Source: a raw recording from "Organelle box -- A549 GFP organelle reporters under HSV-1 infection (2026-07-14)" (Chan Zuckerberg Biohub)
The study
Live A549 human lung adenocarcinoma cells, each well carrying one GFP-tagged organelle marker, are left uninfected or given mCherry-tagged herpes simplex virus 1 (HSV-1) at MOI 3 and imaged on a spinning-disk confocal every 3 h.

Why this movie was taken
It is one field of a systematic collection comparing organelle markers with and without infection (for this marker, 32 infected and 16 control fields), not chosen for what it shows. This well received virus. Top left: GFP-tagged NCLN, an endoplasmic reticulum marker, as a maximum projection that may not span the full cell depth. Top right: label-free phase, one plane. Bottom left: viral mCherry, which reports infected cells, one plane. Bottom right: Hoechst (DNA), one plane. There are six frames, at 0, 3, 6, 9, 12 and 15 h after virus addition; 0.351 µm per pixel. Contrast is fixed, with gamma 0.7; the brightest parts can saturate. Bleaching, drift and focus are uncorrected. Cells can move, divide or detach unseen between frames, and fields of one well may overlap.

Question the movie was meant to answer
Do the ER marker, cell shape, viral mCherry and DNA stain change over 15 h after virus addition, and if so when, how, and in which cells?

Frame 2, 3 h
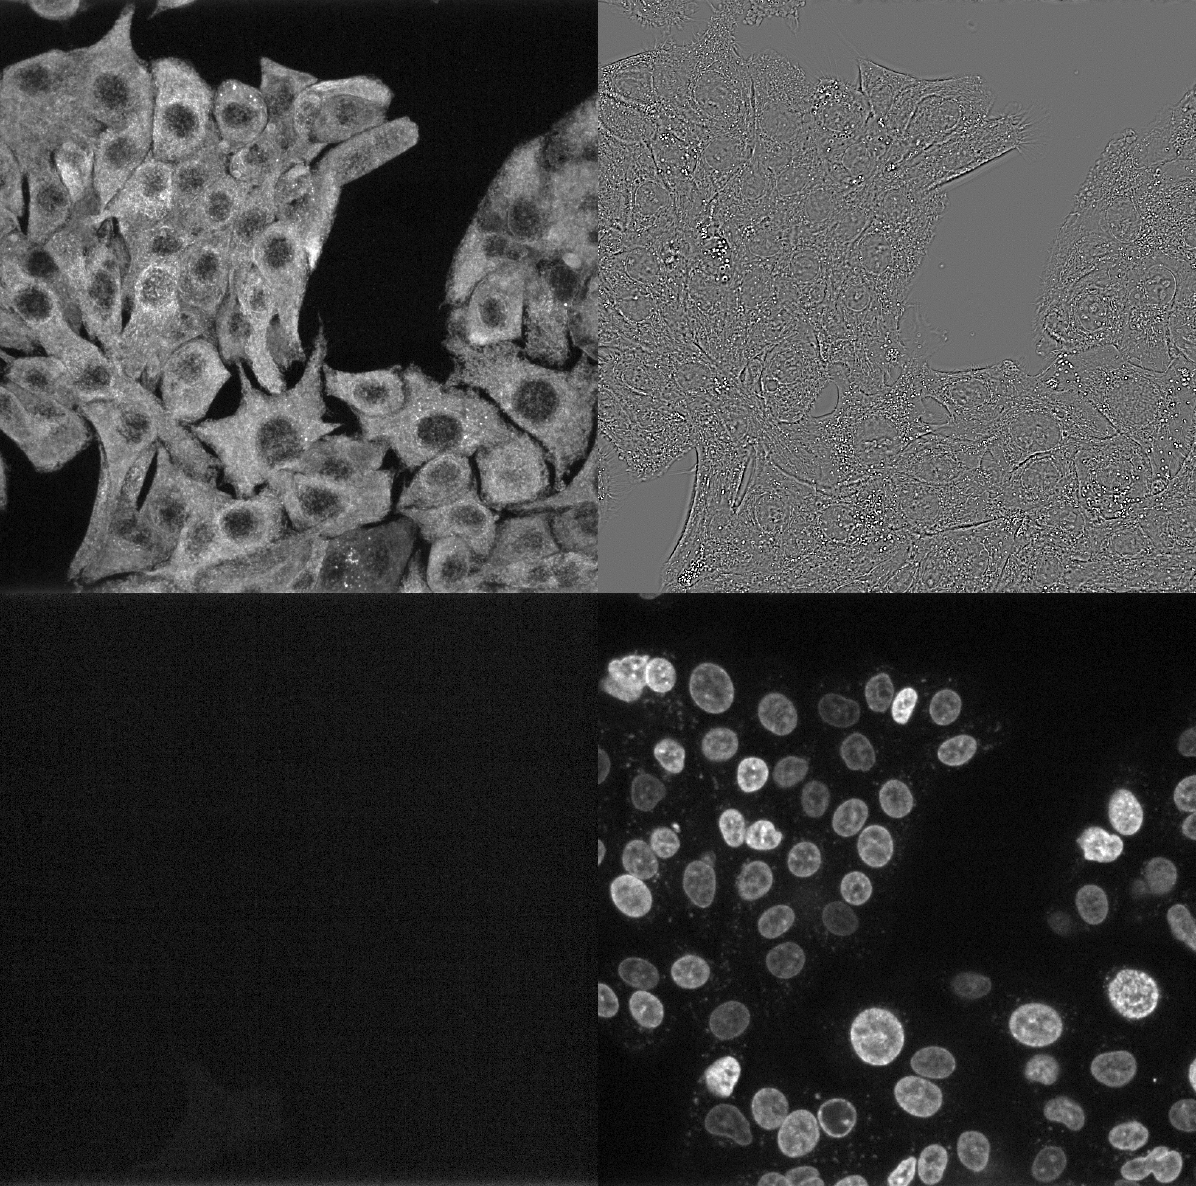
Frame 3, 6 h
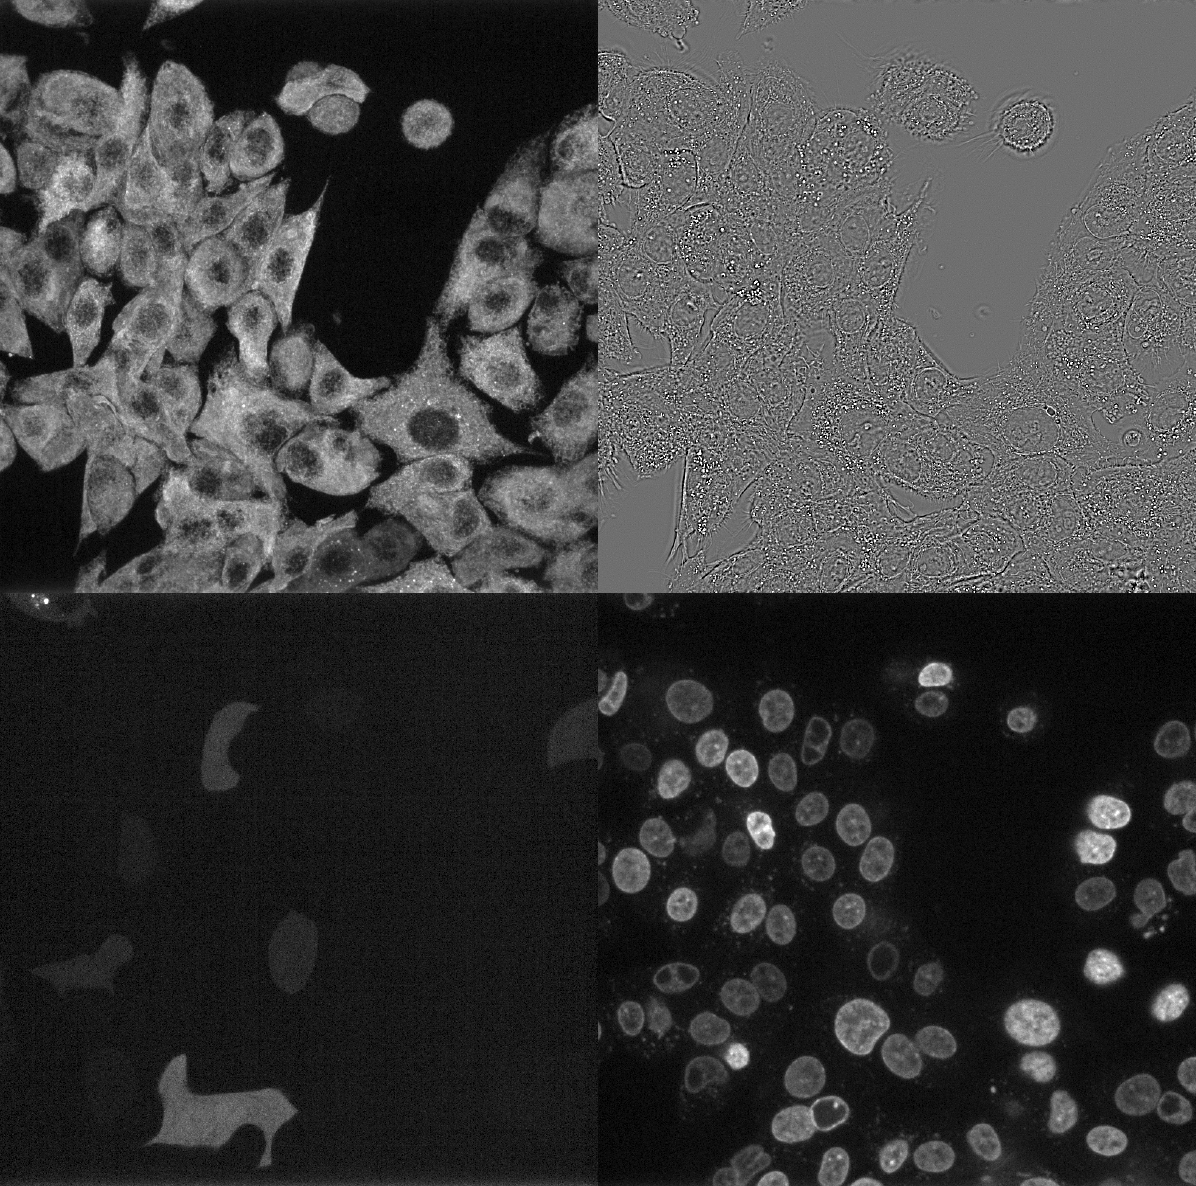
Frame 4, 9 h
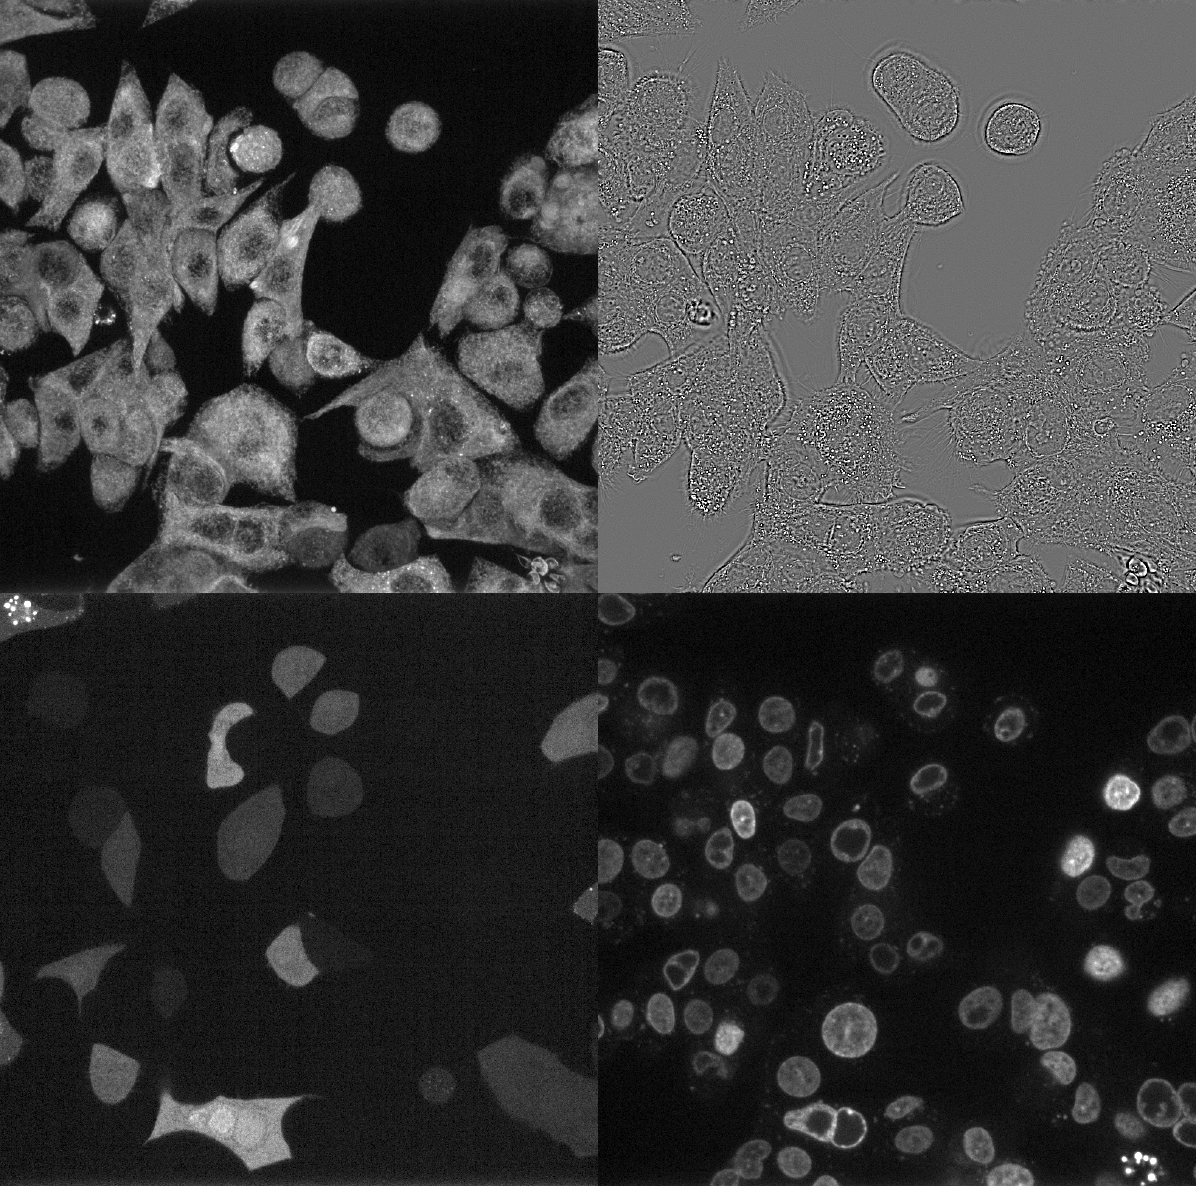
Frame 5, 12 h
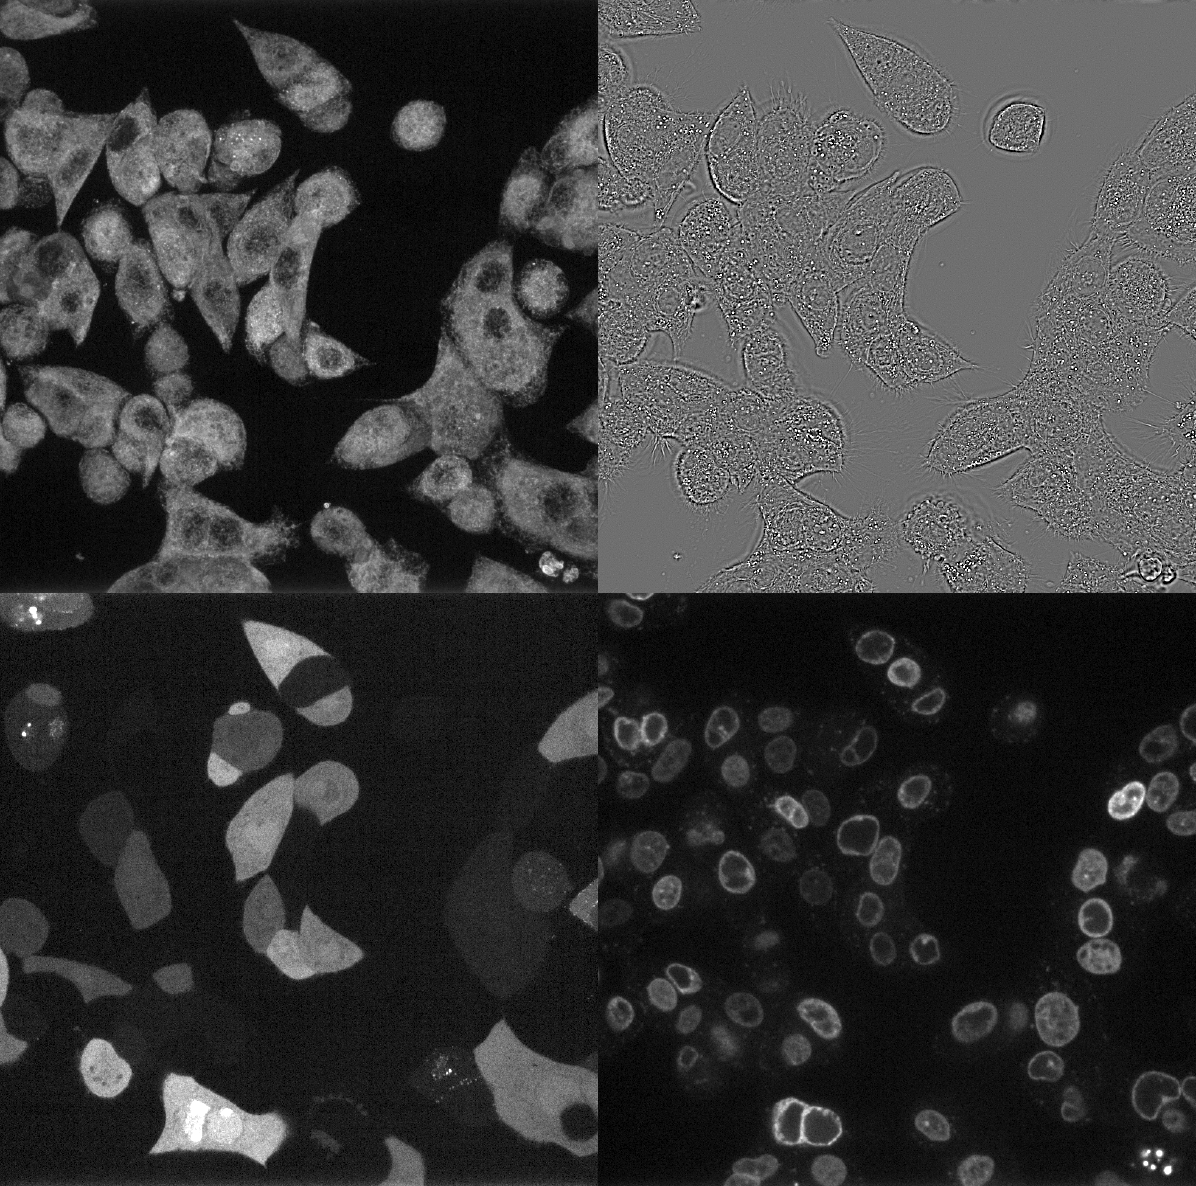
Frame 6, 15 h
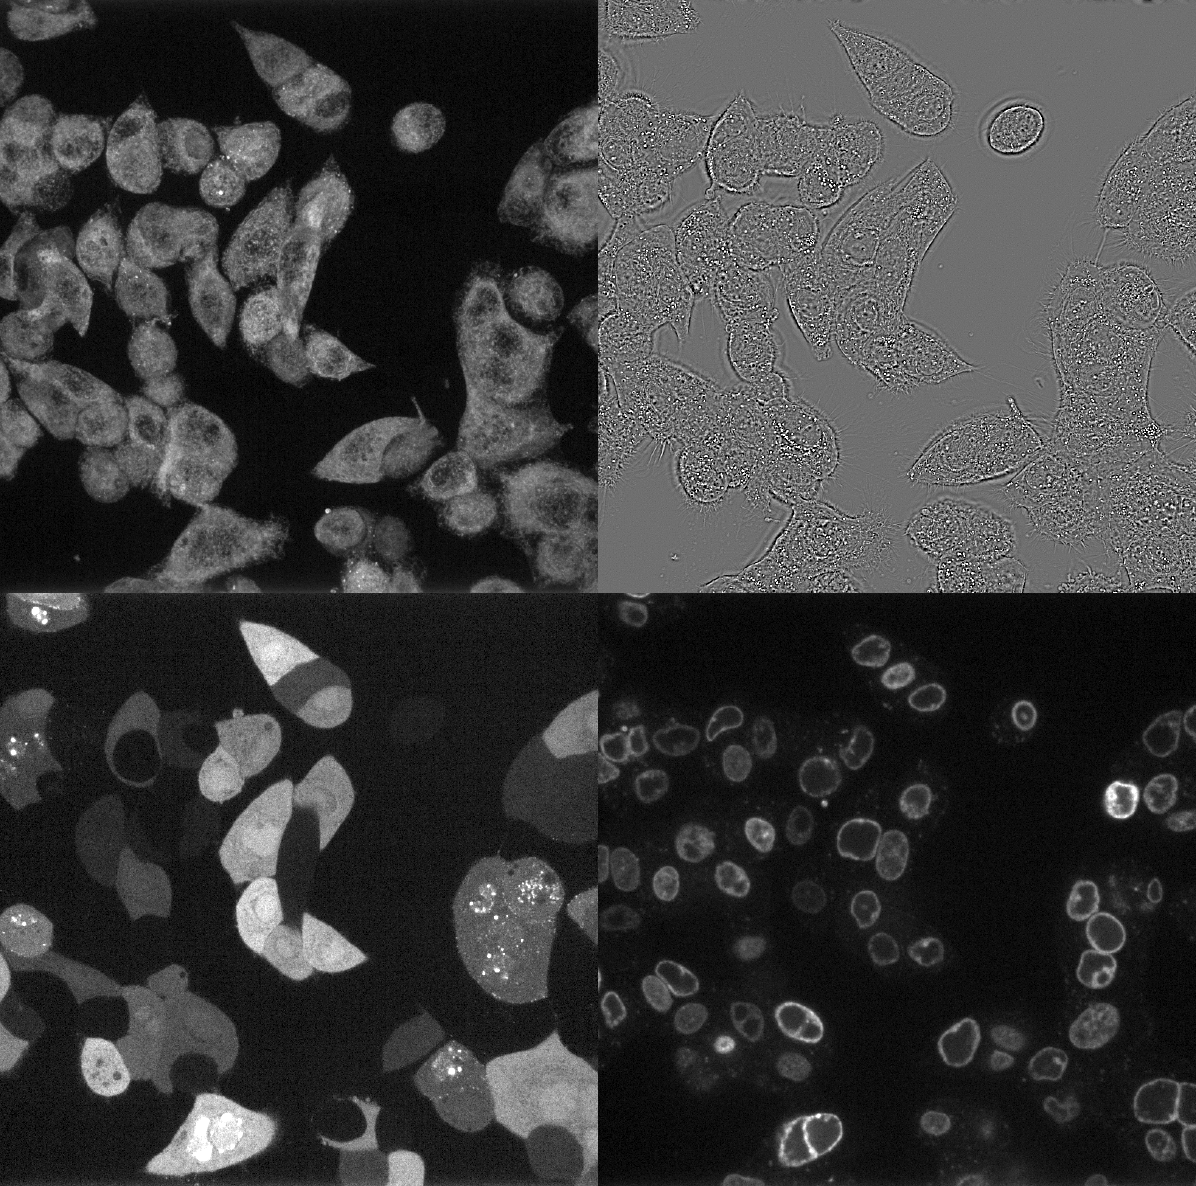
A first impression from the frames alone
A separate mCherry pattern: bright puncta in cells with only modest diffuse reporter. Seen: a cell at the upper-left edge holds bright puncta by 6 h, when most cells are still dark, and more punctate cells appear by 12-15 h, while many of the strongest expressers stay diffuse or nuclear. If puncta simply marked late infection, the brightest cells should show them most. Inference: they may be a different infection course (aggregated or lysosomal reporter, restricted infection), material taken up from dead neighbours, or assembly sites if the tag is on a structural protein.

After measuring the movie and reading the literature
Some herpes-infected nuclei form bright viral-reporter spots
In a minority of herpes-infected lung cells the red viral reporter gathers into bright spots, mostly inside the nucleus, while most neighbours look evenly red; whether the reddest cells truly lack spots cannot be told from these images.

What failed first. The reader's link between puncta and modest diffuse reporter is not established. Punctate nuclei are not dimmer than others (13 of 130; medians 212 vs 174, p=0.57). My own automatic result, 0 of 20 punctate at intermediate-high brightness against 12 of 60 below, vanished when I scored 71 chromatin-marginated nuclei by eye: 9 of 41 vs 0 of 11 for clear spots (p=0.18), 13 of 41 vs 3 of 11 with doubtful and grainy nuclei (p=1.0). The brightest cells cannot be tested, because injected spots are lost there. The needed tests (construct identity, full-depth mCherry, capsid and replication-protein stains, infectious output) cannot be run here.

What stands. Bright puncta are real at the places and times named, occur in all three other infected movies opened, and are absent in both uninfected controls. They also have a location the reader did not give: 89 of 112 strong spots, or 46 of 53 in last frames alone, lie inside the Hoechst outline, which covers only about 30% of reporter area. Weaker spots are less nuclear (26 of 87 in the faintest well-scored class), so the claim covers strong spots only. Lysosomes or engulfed debris therefore do not explain most strong spots, but remain possible for weak cytoplasmic ones. In D1_10 one nucleus pair passed from grains at 9 h to coalesced globules at 15 h. Punctate nuclei have more marginated chromatin (p=0.02, not independent), consistent with advanced infection.

Best explanation, inferred: an mCherry-tagged structural protein, perhaps VP26, forming capsid clusters or aggregates. The nearest paper opened, PMC3432071, describes grainy and aggregated nuclei for tagged VP26. Against this, the record describes a cell-filling reporter, and 52 of 71 marginated nuclei show neither spots nor grains by eye. Detection limits and stage, or a mixed stock, could each account for that; a true two-course infection is possible but now has little support.

Could processing have made it? Display gamma and saturation hide spots in bright cells and can merge globules; size reduction blurs small dots. The mCherry panel is one plane, not a projection, so spots above or below are missed and punctate cells are undercounted. None of these would create spots in infected wells only. Nuclear location assumes that the mCherry and Hoechst planes match, which the record does not state. Three-hour gaps hide onset. Cells, nuclei and fields are not independent; two wells only.

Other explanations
These overlap and need not sum to 100%. (1) Tagged replication-compartment or other nuclear viral protein: about 20%. For: nuclear, grainy. Against: cytoplasmic and edge dots. (2) Ordinary stage or timing and detection limits explain why only some cells are punctate: about 55% for that question. For: detection fails in bright cells; 1 of 14 finally bright nuclei was clearly punctate first; grainy and doubtful nuclei occur at 350-550. Against: 9 of 14 finally bright nuclei had at least one frame with marginated chromatin and unsaturated reporter without scored spots, but the detector misses grains and one of these nine is itself a visibly bright nucleus needing review. (3) Mixed or unstable reporter stock (free mCherry plus fusion): about 30% for that question; nothing tests genotype. (4) Lysosomes or engulfed debris: about 5% for strong nuclear spots; still open for weaker cytoplasmic dots and the cluster at the trinucleate body's upper right. (5) Autofluorescence, bleed-through, noise: under 3%; no matching spots in GFP or Hoechst, controls blank.

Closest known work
PMC3432071 (opened, passages read) is nearest: fluorescently tagged VP26 HSV-1 gives nuclei classed as none, single, grainy or aggregates, varying with tag, cell type and time. Same: grainy nuclei, bright nuclear globules, cell-to-cell variation. Differs: Vero/BHK cells and known tag; there most nuclei become capsid-filled, here most look diffuse. Left as new: only the description in A549 with this unnamed mCherry virus.
PMC7948757 (opened, passages read): live staging of single cells by tagged ICP0/gC and VP26/gM; reporter pattern as stage; different reporters and cells.
PMC6570482, PMC12153267 (abstract openings only): single-cell heterogeneity; late-protein level vs progeny.
PMC6832731, PMC5378911 (seen in search, not opened): chromatin margination and capsids.

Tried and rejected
First spot script gave no output; rewritten. Dropped: 'punctate cells are dimmer' (p=0.57) and 'no puncta at 350-550' (automatic p=0.03; by eye p=0.18 to 1.0). Weakened: '13 of 14 bright nuclei never punctate': only 10 of 14 had a testable frame (marginated, unsaturated), 9 without scored spots and 1 with; some track links jump up to 27 pixels. Replaced: '61 of 71 non-punctate' by 52 of 71 with neither spots nor grains by eye. Detector recall at amplitude 400 in cells below 350: 63-75 of 78 for spot sigma 1.2-3.5 pixels but 23 of 78 at sigma 5, so large globules are undercounted. Debris, bleed-through and noise rejected as causes of the strong nuclear spots.

